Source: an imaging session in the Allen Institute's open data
# Two neighbours followed the task more closely than the neuron that earned the water

For about seventeen minutes, one neuron in a mouse's motor cortex controlled a water spout. It won 69 of 80 trials, which looks like skilled control. Yet its bursts did not grow with practice, and they were only modestly more frequent during trials than between them, when they could earn nothing.

The structure of the task showed more clearly in its neighbours, which had no control over the spout. Two of them, almost silent at rest, were active around nearly every reward, and tended to stay quiet early in the trials that would fail. Five others formed a group that fell silent when water arrived and often burst as licking slowed. On average this group rose about half a second ahead of the controlling neuron, both in trials and between them. One reading, which a single session cannot prove, is that the mouse entered a general state of effort and an already active cell was carried along.

## The circuit and the experiment

The cells lie 125 µm deep in primary motor cortex, in the upper part of layer 2/3. Excitatory neurons in this layer combine sensory and motor input, excite one another, and drive the deeper neurons that send commands to the brainstem and spinal cord. In this four-and-a-half-month-old male mouse they carried GCaMP6s, a slow calcium indicator that brightens after spikes. Twenty cells chosen by the experimenter were followed through four minutes of rest and then through the task. Activity is given as a percentage above a cell's baseline brightness, and "active" means more than double that baseline.

On each trial the spout withdrew by up to 7 mm and a tone sounded. Whenever one chosen cell, the conditioned neuron, rose above a threshold, the spout stepped back toward the mouth. If it covered 6 mm within ten seconds, a lick released water. The spout followed this cell with a delay of about 0.1 s, and its speed tracked the cell closely (correlation 0.89, against at most 0.40 for any other). Every trial was followed by a phase of about two seconds set aside for blue-light stimulation, starting 2.3 s after any water. Whether light reached the mouse is unknown.

In a study of this task across ten mice, the conditioned neuron's response roughly doubled within 40 trials while most neighbours changed little (Daie and colleagues, 2026, bioRxiv preprint). This session departs from that average. How much earlier training this mouse had is unknown.

## 1. The conditioned neuron succeeded without clearly getting better

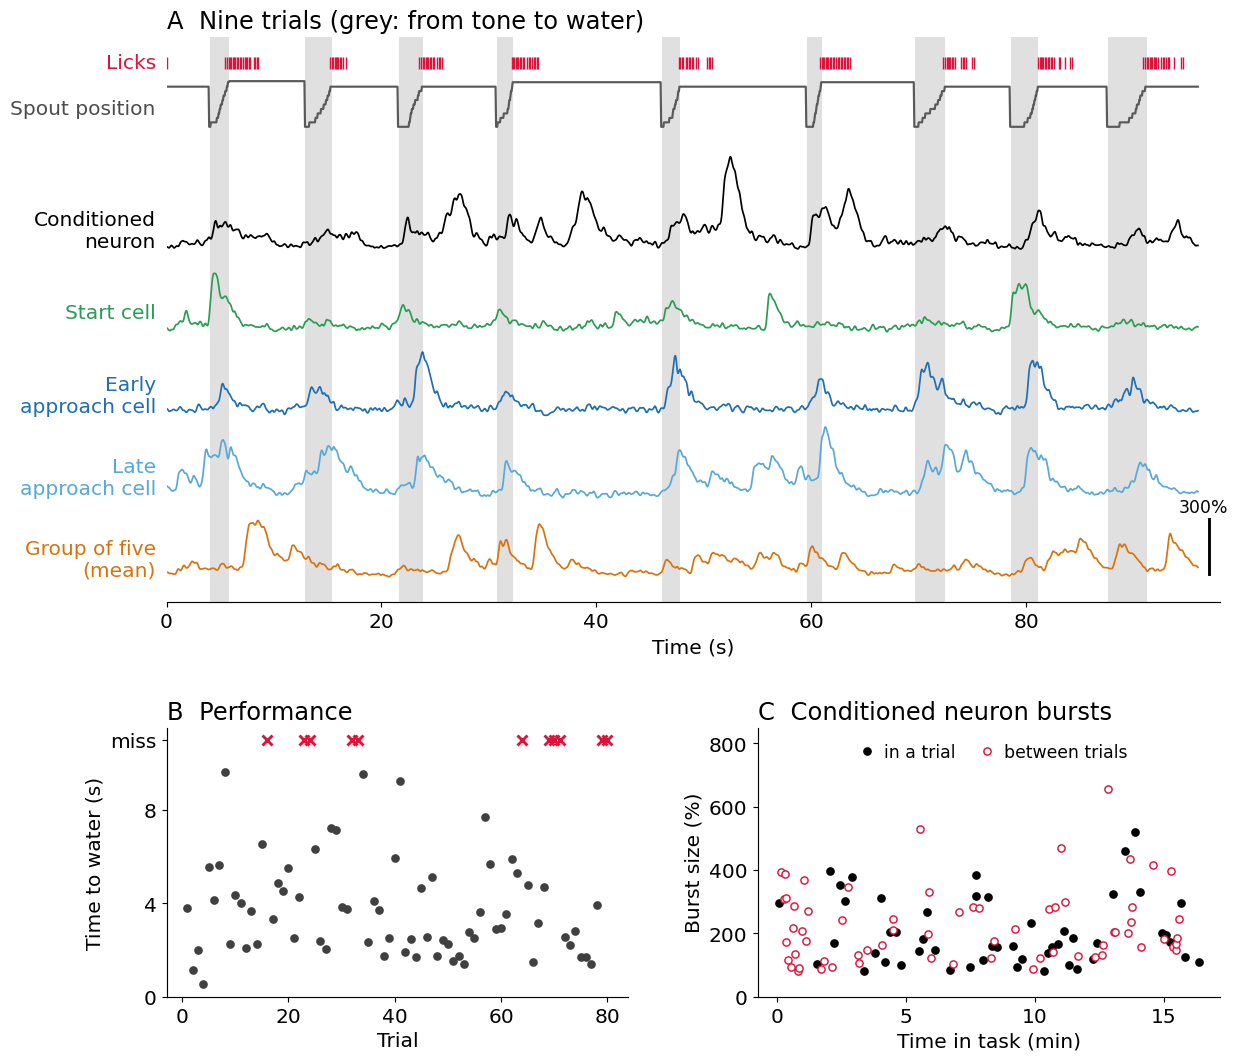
The conditioned neuron won its first 15 trials. It was at its brightest during the opening 78 seconds, about 1.7 times its later average, and then settled to a level that it held to the end. Neither the size of its bursts within trials nor its activity in the last second before water grew with practice (rank correlations −0.02 and 0.08). Successful trials took a median of 3.3 s.

Successes did become somewhat quicker after the opening trials (rank correlation −0.31). But the experimenter also adjusted the threshold. It was lowered for trials 36 to 63, which were all won. Once it was raised again, successes stayed quick but six of the last 17 trials were missed. With misses counted and the threshold held fixed, the cell's activity gives no improving trend.

Of the neuron's 115 bursts, 50 began within trials and 65 between them (panel C). Trials filled only 38% of the session, however, and after the opening 78 seconds bursts were about 1.5 times as frequent within trials as between them. Bursts that followed a reward were as large as those that moved the spout, with medians of 199% and 170%. They also carried a cost, because a new trial waited for the cell to fall quiet. About half the intervals were prolonged, by 117 s in all.

The overall rate rose from 3.8 bursts per minute at rest to 6.9 in the task. Played through the spout's rule, the resting activity would have won only 38% of trials, or 52% after allowing for its dimmer baseline. The task activity, shifted to random times, would still have won about 80%, against the actual 86%. Timing did contribute: starting from any moment when the cell was quiet, as real trials did, the spout would have arrived in 74% of attempts and needed a median of 5.7 s, compared with 3.8 s over real trials including misses.

One explanation is that engagement raised the drive to the cell enough to clear an easy threshold, set only about 40% above its baseline. With water arriving from the first trial, there may have been little error to drive plasticity.

## 2. Two neighbours followed the approach more faithfully

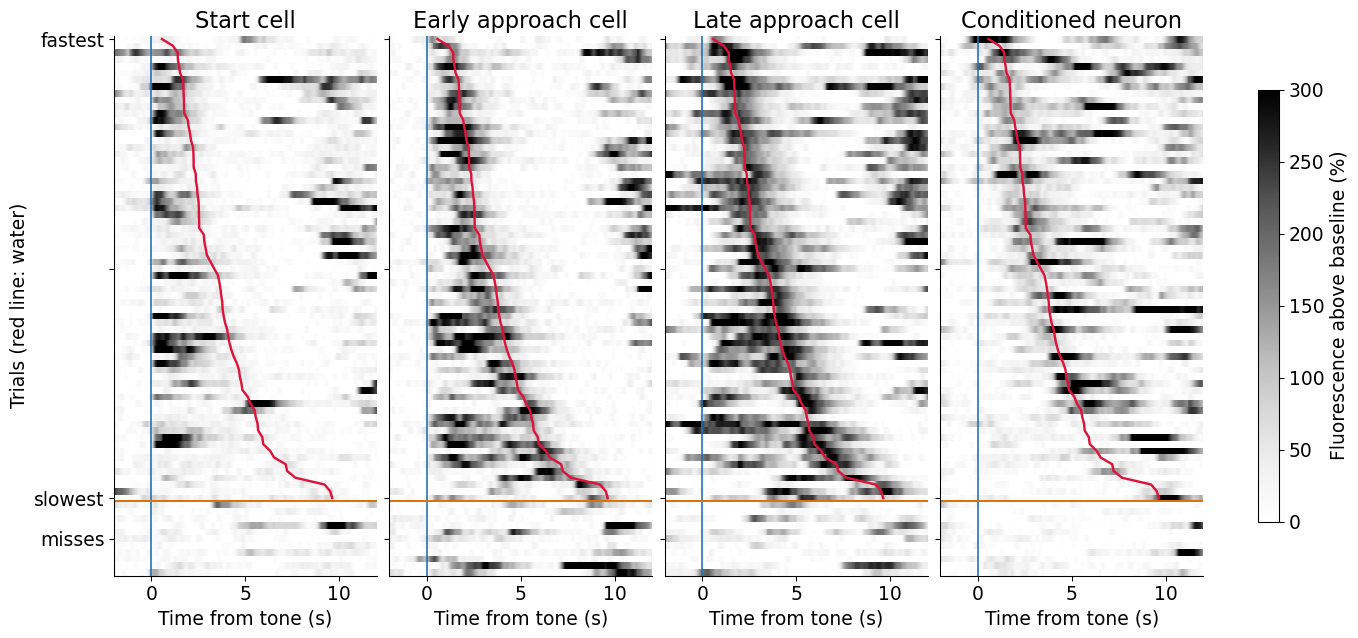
Each row in this figure is a trial, ordered by the time taken to get water. Two cells, here called the approach pair, trace that time closely. The early one peaked 0.4 s before water, at 173% on average, and fell to half by 0.6 to 0.7 s after it, whether the trial had been short or long. The late one peaked 0.2 s after water, at 245%. They were active around 65 and 68 of the 69 rewards. The conditioned neuron reached that level around only 49, because weak activity could also inch the spout home.

The task recruited this pair almost from silence. They were active for under 5% of the rest period, but for 38% and 39% of the time within trials. Their correlation with each other rose from 0.10 to 0.53. Neither peak changed clearly over the session.

Both cells grew four to five times stronger as the spout came from its farthest to its nearest positions. They did not seem to be simple vibration detectors, since 25 isolated spout steps evoked no reliable response. Nor did they simply accompany tongue contact: they rose well before it and faded while licking continued.

Their activity did coincide with small shifts of the brain, mostly under 2 µm, which shared about a quarter of their variance. The signal is unlikely to be an image artefact, since it was just as large near rewards when the brain was still. More probably the shifts betray a bodily action. One guess is that the pair carries a posture or preparation to drink, which builds as the spout nears and is released when water arrives. It could also reflect the felt nearness of the spout, which in the published task carries a pole for the whiskers to touch.

## 3. Two cells answered the start of a trial strongly, but only sometimes

Sixteen of the twenty cells brightened in the first second of a trial. The typical rise was small, about 26%, and much of it may be background glow from surrounding axons and dendrites.

The start cell, at the left of the same figure, gave the largest response. On 28 of 80 trial starts it burst, by 190% on average. On the others it rose only 15%, no more than the background. It did not adapt, bursting on 38% of starts that followed a reward in the first half of the session and on 40% in the second.

Its trigger may have been the departing spout. Its rise began about 0.1 s after the spout started to withdraw, at or slightly before the tone. After a reward, when the spout had the full distance to travel, it burst on 27 of 69 starts. After a miss, with the same tone but a shorter withdrawal, it burst on 1 of 11. That exception followed the one miss in which the spout had nearly arrived. The counts are small (p = 0.09), and the mouse may also have been less attentive after misses.

A second cell responded just as promptly, bursting on 24 starts by about 150%. The two picked their trials almost independently, bursting together 11 times where chance would give eight. The pattern would fit a fast sensory input, perhaps from the whiskers, that lands near each cell's burst threshold. Reflex movements that vary between trials could look the same.

## 4. Five cells fell silent at the water, then burst together

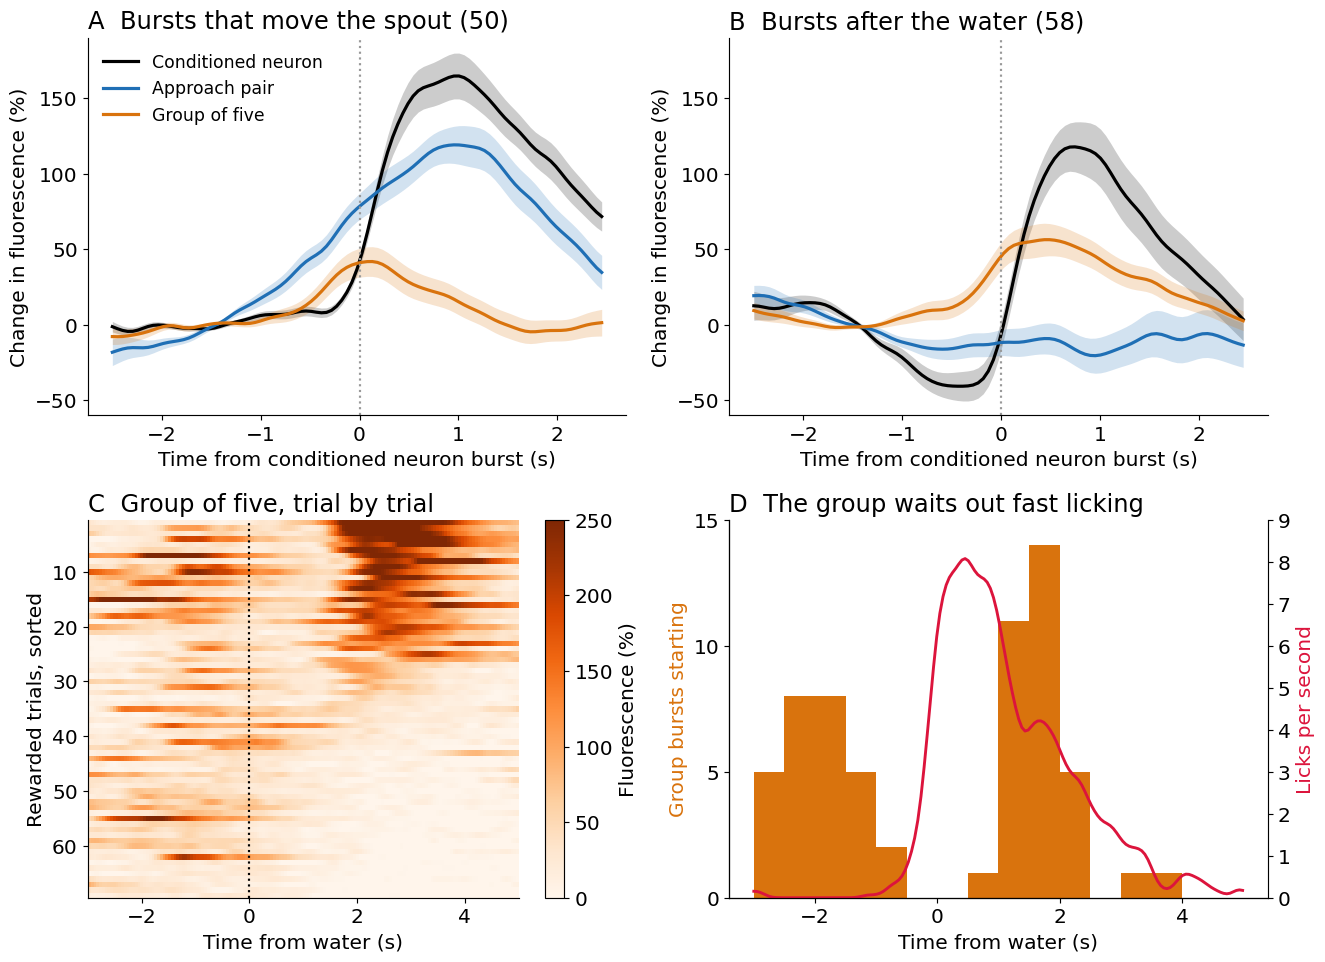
Most of this population quietened as water arrived. Thirteen of the twenty cells dimmed significantly between the end of the approach and about one second after the reward.

Five cells then came back together (panels C and D). The group produced 99 bursts during the task, but only one began between 0.5 s before and 1 s after water, where chance would put ten. In that first second the tongue was working at eight licks per second. Over the next 1.5 s, as licking dropped to about four per second, 30 bursts began, at a median of 1.6 s after water.

This return happened after 30 of the 69 rewards and was about as common late in the session as early. The five tended to take part or stay out together. Their responses correlated from trial to trial at 0.47, against 0.10 for other pairs, and at 0.41 against zero once shared background was discounted. Each also had bursts of its own, so they are not one cell seen five times.

Whether the group existed before the task is unclear. At rest its members correlated at 0.36, against 0.14 for other pairs, but this came entirely from two brief episodes in which most of the twenty cells brightened. Outside those 20 seconds the five were uncorrelated (0.03).

The burst did not mark the end of licking. Its timing did not follow the first pause in licking, and in 27 of the 30 cases the tongue touched the spout again within half a second. Indeed, about two seconds after water the mouse licked more when the group had burst than when it had not (4.3 against 2.8 licks per second, p = 0.008).

Shared input or mutual excitation could bind such a group. A plausible guess is that it serves a movement, such as repositioning the paws or jaw, that is held back during the first rapid licks and accompanies the slower ones. Calcium cannot tell whether the silence reflects inhibition or a loss of drive.

## 5. The group tended to lead the conditioned neuron in both settings, the pair only in trials

The conditioned neuron's useful and useless bursts offer a natural comparison (panels A and B above). A cell closely tied to its firing should accompany both kinds. A cell tied to the task should accompany only the useful kind.

On average, the group of five accompanied both. It had risen by 39 percentage points at the onset of bursts within trials, and by 42 at the onset of 58 bursts that began more than a second after water. It reached half its rise about 0.6 s ahead of the conditioned neuron in the first case and 0.4 s ahead in the second. Both rises exceeded those at matching times in other trials (p < 0.01), although shared timing explained about half of the first.

The link was intermittent. The group rose by more than 30 points at about half of the bursts within trials and only a third of those after water. Conversely, about half of its own bursts had a conditioned neuron burst starting within a second, against 21% by chance.

The approach pair had risen by 78 points at bursts within trials, with the early cell leading by about 0.7 s. Around bursts after water it fell by 13, still fading from the reward. The conditioned neuron can therefore fire at full strength without a rise in the pair. The twelve remaining cells changed little on average in either case.

This suggests two influences on the conditioned neuron: a task signal, visible in the pair, and a second pattern, visible in the group, that recurs regardless of whether water is on offer. That could explain some of the activity that spilled outside trials.

The evidence stops well short of a connection. Half a second is far too long for one synapse and better fits successive stages of a movement. On held-out trials, these seven cells reduced the error in forecasting the conditioned neuron by only 3% beyond its own recent history. And the group showed no reliable rise before the neuron's 15 bursts at rest. Most of what drives the conditioned neuron lies outside this sample.

## 6. The neighbours told slow successes from failures

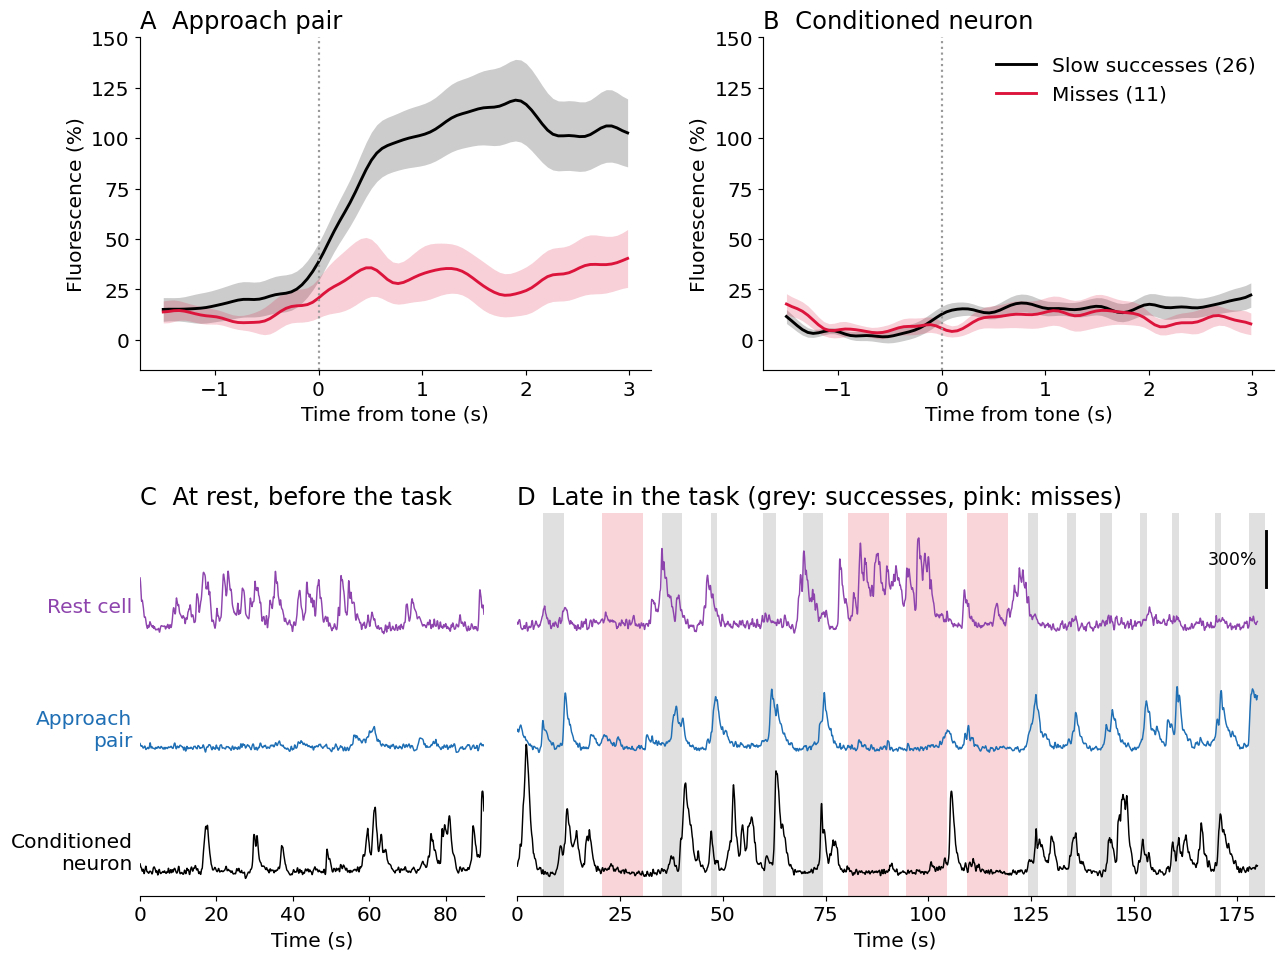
Nine of the eleven misses came in runs of two or three, somewhat more clustering than the changes of threshold explain (p = 0.04). The fairest comparison is with the 26 slow successes, which took more than four seconds and so also began with little progress.

During the first two seconds the conditioned neuron looked the same on both kinds of trial, at 15% before a success and 12% before a miss, as expected when only slow trials are compared. The spout's position did not differ reliably either. But the approach pair was already at 95% before a success and only 30% before a miss (p = 0.004). The gap held when only trials that followed a reward were compared. The start cell showed a similar gap, 93% against 20%. The small, widespread response to trial onset was intact on misses, so the start still seems to have registered in the cortex.

The warning was imperfect. The pair stayed below 50% on seven of the 11 misses, but also on eight of the 26 slow successes, and it did not reliably separate the very slowest successes from misses. Many misses nevertheless look like trials on which the attempt was slow to get going. This also qualifies the first finding: success was often foreshadowed seconds earlier in other cells.

One cell ran opposite to the task (panels C and D). It was active for 27% of the rest period and only 8% of the task, whereas 18 of the 20 cells were more active in the task. During the longest lapse, three misses spanning 44 s, it was active 56% of the time, having begun on the preceding trial. The late approach cell was never active in that stretch, though the early one sometimes was. Then the rest cell fell silent, the pair returned, and seven successes followed.

Mice are known to switch between engaged and disengaged states that track arousal and movement (Hulsey and colleagues, 2024, Cell Reports). This episode looks like a brief return to the resting state. It is only one episode, however, and the rest cell was not reliably raised on the other misses.

## 7. Two cells kept to the gap between trials

Two further cells burst almost only between trials. One began 30 of its 31 bursts in the interval after a reward, and the other 24 of its 28, although these intervals filled just 57% of the session. Each took part after well under half of the rewards. Their bursts typically started about 3.8 s after water, when licking had largely stopped.

These cells complete a loose cycle that runs from the start cells through the approach pair, the pause for drinking and the group of five, and into the wait. They resemble the neurons active before trials in which Daie and colleagues found the strongest changes of connectivity with learning, and which those authors interpret as preparatory. Here their activity before the tone did not predict how quickly the next trial was won (rank correlations weaker than 0.2). They may equally reflect the mouse settling after a drink, or the blue-light phase, since most of their bursts began during or after it.

## What this session can and cannot say

In this mouse, a high success rate concealed a conditioned neuron that was only loosely tied to the trial, among neighbours that divided the trial into distinct stages. On slow trials, the early sign of success came from cells that it could fire without.

These are twenty hand-picked cells, so the fractions do not describe layer 2/3 as a whole, and the groups were recognised in the same recording that describes them. Small signals may include background glow, though the pair's and the group's rises survived discounting it. Licks that touched the spout were the only bodily movement measured directly, so every proposed action remains a guess. No cell clearly rose at the onset of the blue-light phase, and the group's return usually came before it, but an effect on later activity cannot be excluded.

